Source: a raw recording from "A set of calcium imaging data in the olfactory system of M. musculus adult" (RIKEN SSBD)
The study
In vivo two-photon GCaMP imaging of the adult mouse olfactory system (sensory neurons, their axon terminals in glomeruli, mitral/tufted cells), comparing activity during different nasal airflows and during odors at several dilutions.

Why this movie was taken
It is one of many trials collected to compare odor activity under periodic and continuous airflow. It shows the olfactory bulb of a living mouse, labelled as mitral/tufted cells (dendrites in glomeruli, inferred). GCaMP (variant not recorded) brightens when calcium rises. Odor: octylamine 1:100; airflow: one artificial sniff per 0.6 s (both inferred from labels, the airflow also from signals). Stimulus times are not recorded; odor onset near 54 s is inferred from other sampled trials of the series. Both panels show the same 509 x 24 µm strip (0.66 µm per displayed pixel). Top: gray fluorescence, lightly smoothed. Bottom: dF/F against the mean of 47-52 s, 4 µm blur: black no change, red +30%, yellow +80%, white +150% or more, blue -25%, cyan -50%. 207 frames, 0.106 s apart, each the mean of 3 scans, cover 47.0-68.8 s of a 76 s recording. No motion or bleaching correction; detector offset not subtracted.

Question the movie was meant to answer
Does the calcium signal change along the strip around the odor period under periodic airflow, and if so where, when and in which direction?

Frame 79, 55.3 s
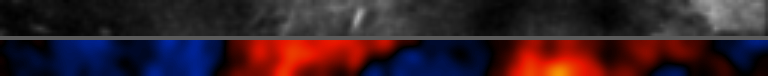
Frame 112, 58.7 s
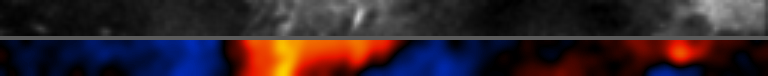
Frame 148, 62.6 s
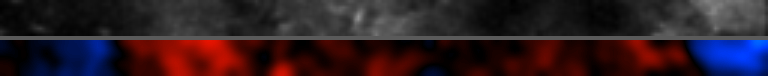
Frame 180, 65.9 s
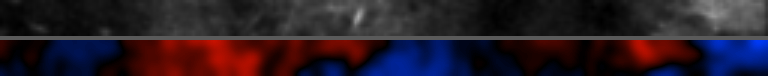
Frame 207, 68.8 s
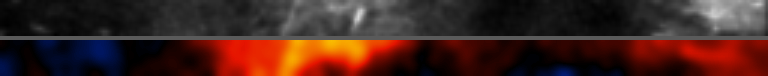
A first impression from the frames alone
The late post-odor rise has a different spatial pattern from the odor response. Seen: during odor the hottest compartment is a narrow streak about 185-190 µm from the far end, with a wedge fading toward the patch. From about 66 s the hottest compartment is an arch at about 190-245 µm that includes an oblique process. It leaves a weaker pocket inside and slightly overruns the odor response's far-end border. The former odor hot streak no longer dominates. Inference: the late state is probably not just the same receptor input returning at lower strength. Different tufts or dendrites, perhaps of other sister cells or a neighbouring glomerulus, may carry it, through rebound or recurrent excitation. Residual octylamine at lower concentration could also recruit a different subset.

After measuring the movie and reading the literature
After the smell, a different dendrite pattern lights up
In one spot of one mouse's smell centre, the slow activity that builds up after an odor ends differs in its fine spatial pattern from the odor response in all four trials, clearly in three and weakly in one, while a large shared part lights up both times.

The cause cannot be tested with these files: there is no receptor imaging, odor sensor, blank trial or calcium-independent channel. What follows is about one field in one mouse, four trials of one odor concentration.

After the octylamine response ends near 61 s, the middle of the strip falls silent and then brightens again from about 62.5 s, in 4 of 4 trials. In trial 15, recorded longest, the rise lasts until about 69 s and then holds. The reader said that this late activity has a different spatial pattern. It does, though less completely than described.

In dF/F, odor and late maps correlate at 0.50, 0.68, 0.77 and 0.83 in trials 16, 15, 13 and 14, while late maps of different trials agree at 0.87-0.95 in all six pairs. Matching brightness in Oca_16 does not remove the gap (0.54). Two elements account for much of it. The streak at 184-189 um falls relative to its surroundings in 4 of 4 trials, strongly in two and least in Oca_14 (0.95 to 0.84). A strip at 145-153 um joins in 4 of 4, after removing what its neighbour explains.

Several measurements pull the other way. In plain brightness change, odor and late maps are 0.84-0.92 alike. Between 200 and 265 um, including the arch and its weak pocket, they match at 0.91-0.94: the wedge is largely the same neuropil active twice. The oblique process gains relative to the wedge only in the two continuous trials. Measured from the post-odor trough, late maps agree less well, 0.61-0.90, and no better across airflows than odor maps do. The late map therefore looks alike in periodic and continuous air, but independence from airflow is not shown.

My smoothing, window choice and a uniform brightening do not produce the effect. Dividing by a dim baseline enlarges it. Shift and focus terms explain 14-28% of the late map, but a landmark dims, and a small axial shift cannot be excluded.

I infer, at about 60%, a real post-odor state in which shared neuropil returns with its flank reweighted. Residual odor remains the main rival. Sister cells, juxtaglomerular cells and a neighbouring glomerulus cannot be told apart.

Post-odor ensembles that differ from odor ensembles are known across glomeruli in the mouse bulb (PMC13066794). What I did not find in print is the reweighting among fine elements beside a shared wedge. The source paper could not be read.

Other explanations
1. Same input, same elements, weaker (scale factor only): about 8% for the whole field. For: dF maps r 0.84-0.92. Against: late maps agree between trials better than odor and late do, in dF (0.93-0.98 vs 0.84-0.91) and dF/F (0.87-0.95 vs 0.46-0.79). It describes the wedge well (4 of 4).
2. Residual octylamine, about 17%: a rise for 6-7 s then a plateau, the gap at 61-62 s, and the 470-509 um odor-responding patch dipping below baseline argue against. But that patch ends 15-22% above baseline in trial 15, which does not exclude it. Airflow agreement does not exclude it either.
3. Focus or tissue displacement, about 8%: far-left landmark correlation 0.95-0.99 and shift/focus terms explain 14-28%; the shifts and the dimming listed under observation count for it. Axial movement is not testable in one channel.
4. Spill from 70-150 um neuropil, about 4% as whole cause: explains part of the 145-153 um strip (0.61 to 0.51 in Oca_16, 0.28 to 0.16 in Oca_13). With that strip cropped out, 160-262 um, odor-late r is still 0.66, 0.72, 0.79, 0.89 vs late-late 0.90-0.96.
5. Return of the pre-odor pattern, about 3%: pre-odor windows carry at most 4% of it; covariance maps resemble the late map only in continuous trials (0.61, 0.57 vs -0.21, 0.04).
6. Diffuse brightening: dark areas rise 28-47% in dF/F, but only 0.003-0.008 display units; removing it leaves r at 0.51, 0.69, 0.75, 0.83.

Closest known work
Nearest: PMC13066794 (opened, passages). Mouse M/T glomerular dendrite calcium imaging: ensembles active during and after odor are nearly mutually exclusive and anticorrelated, and post-odor activity persists. Same: a persistent post-odor pattern that differs from the odor pattern, in the same signal type. Differs: it pools each glomerulus as one unit; here the maps are positively correlated, one wedge is active in both periods, and the difference lies between elements a few um apart. That finer scale is what is left as new, in one field.
PMC3578271 (opened, passages): separate juxtaglomerular ON and transient OFF cells.
PMC6397952 (opened, passages): some M/T cells respond to concentration decrements.
PMC5890244 (opened, passages): sister M/T cells respond diversely; first sniff after onset only.
PMC6175855 (opened, passages): compartments of one optogenetically driven glomerulus have different offsets.
PMC3610170 (opened, passages): apparent offset responses can follow sniff bursts in awake mice.
PMC8059884 (opened, passages): glutamate input to M/T dendrites can outlast the odor or rise slowly.
PMC3761593 (tried, not in the open collection): odor afterimage in the bulb, title only.

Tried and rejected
Could processing make it? Extra blur: no, without my added blur r stays 0.49, 0.67, 0.76, 0.83; the file's own light smoothing and 3-scan averaging cannot be undone but act equally on both periods. Window choice: no, equal late windows keep it. Excerpting: the main movie stops at 68.8 s, while trial 15 shows the plateau. dF/F division and unknown black level: they change the size of the effect (0.50 vs 0.64 vs 0.84 for Oca_16) but late-late exceeds odor-late in each version. Trough baseline: it lowers late-late to 0.61-0.90 and odor-late to 0.26-0.74, and cross-trial ranges then overlap (odor-late 0.27-0.78), because the trough holds odor residue. Saturation <0.1%, no repeated frames. Registration control recovered 3 and 1.5 um as 2.83 and 1.56 um. Rejected: arch and pocket as new late features; my earlier wording that the oblique process gains, true in only 2 of 4 trials. Undecided: spontaneous event in Oca_13 fits both maps equally (0.35, 0.34). First registration call failed and was redone.

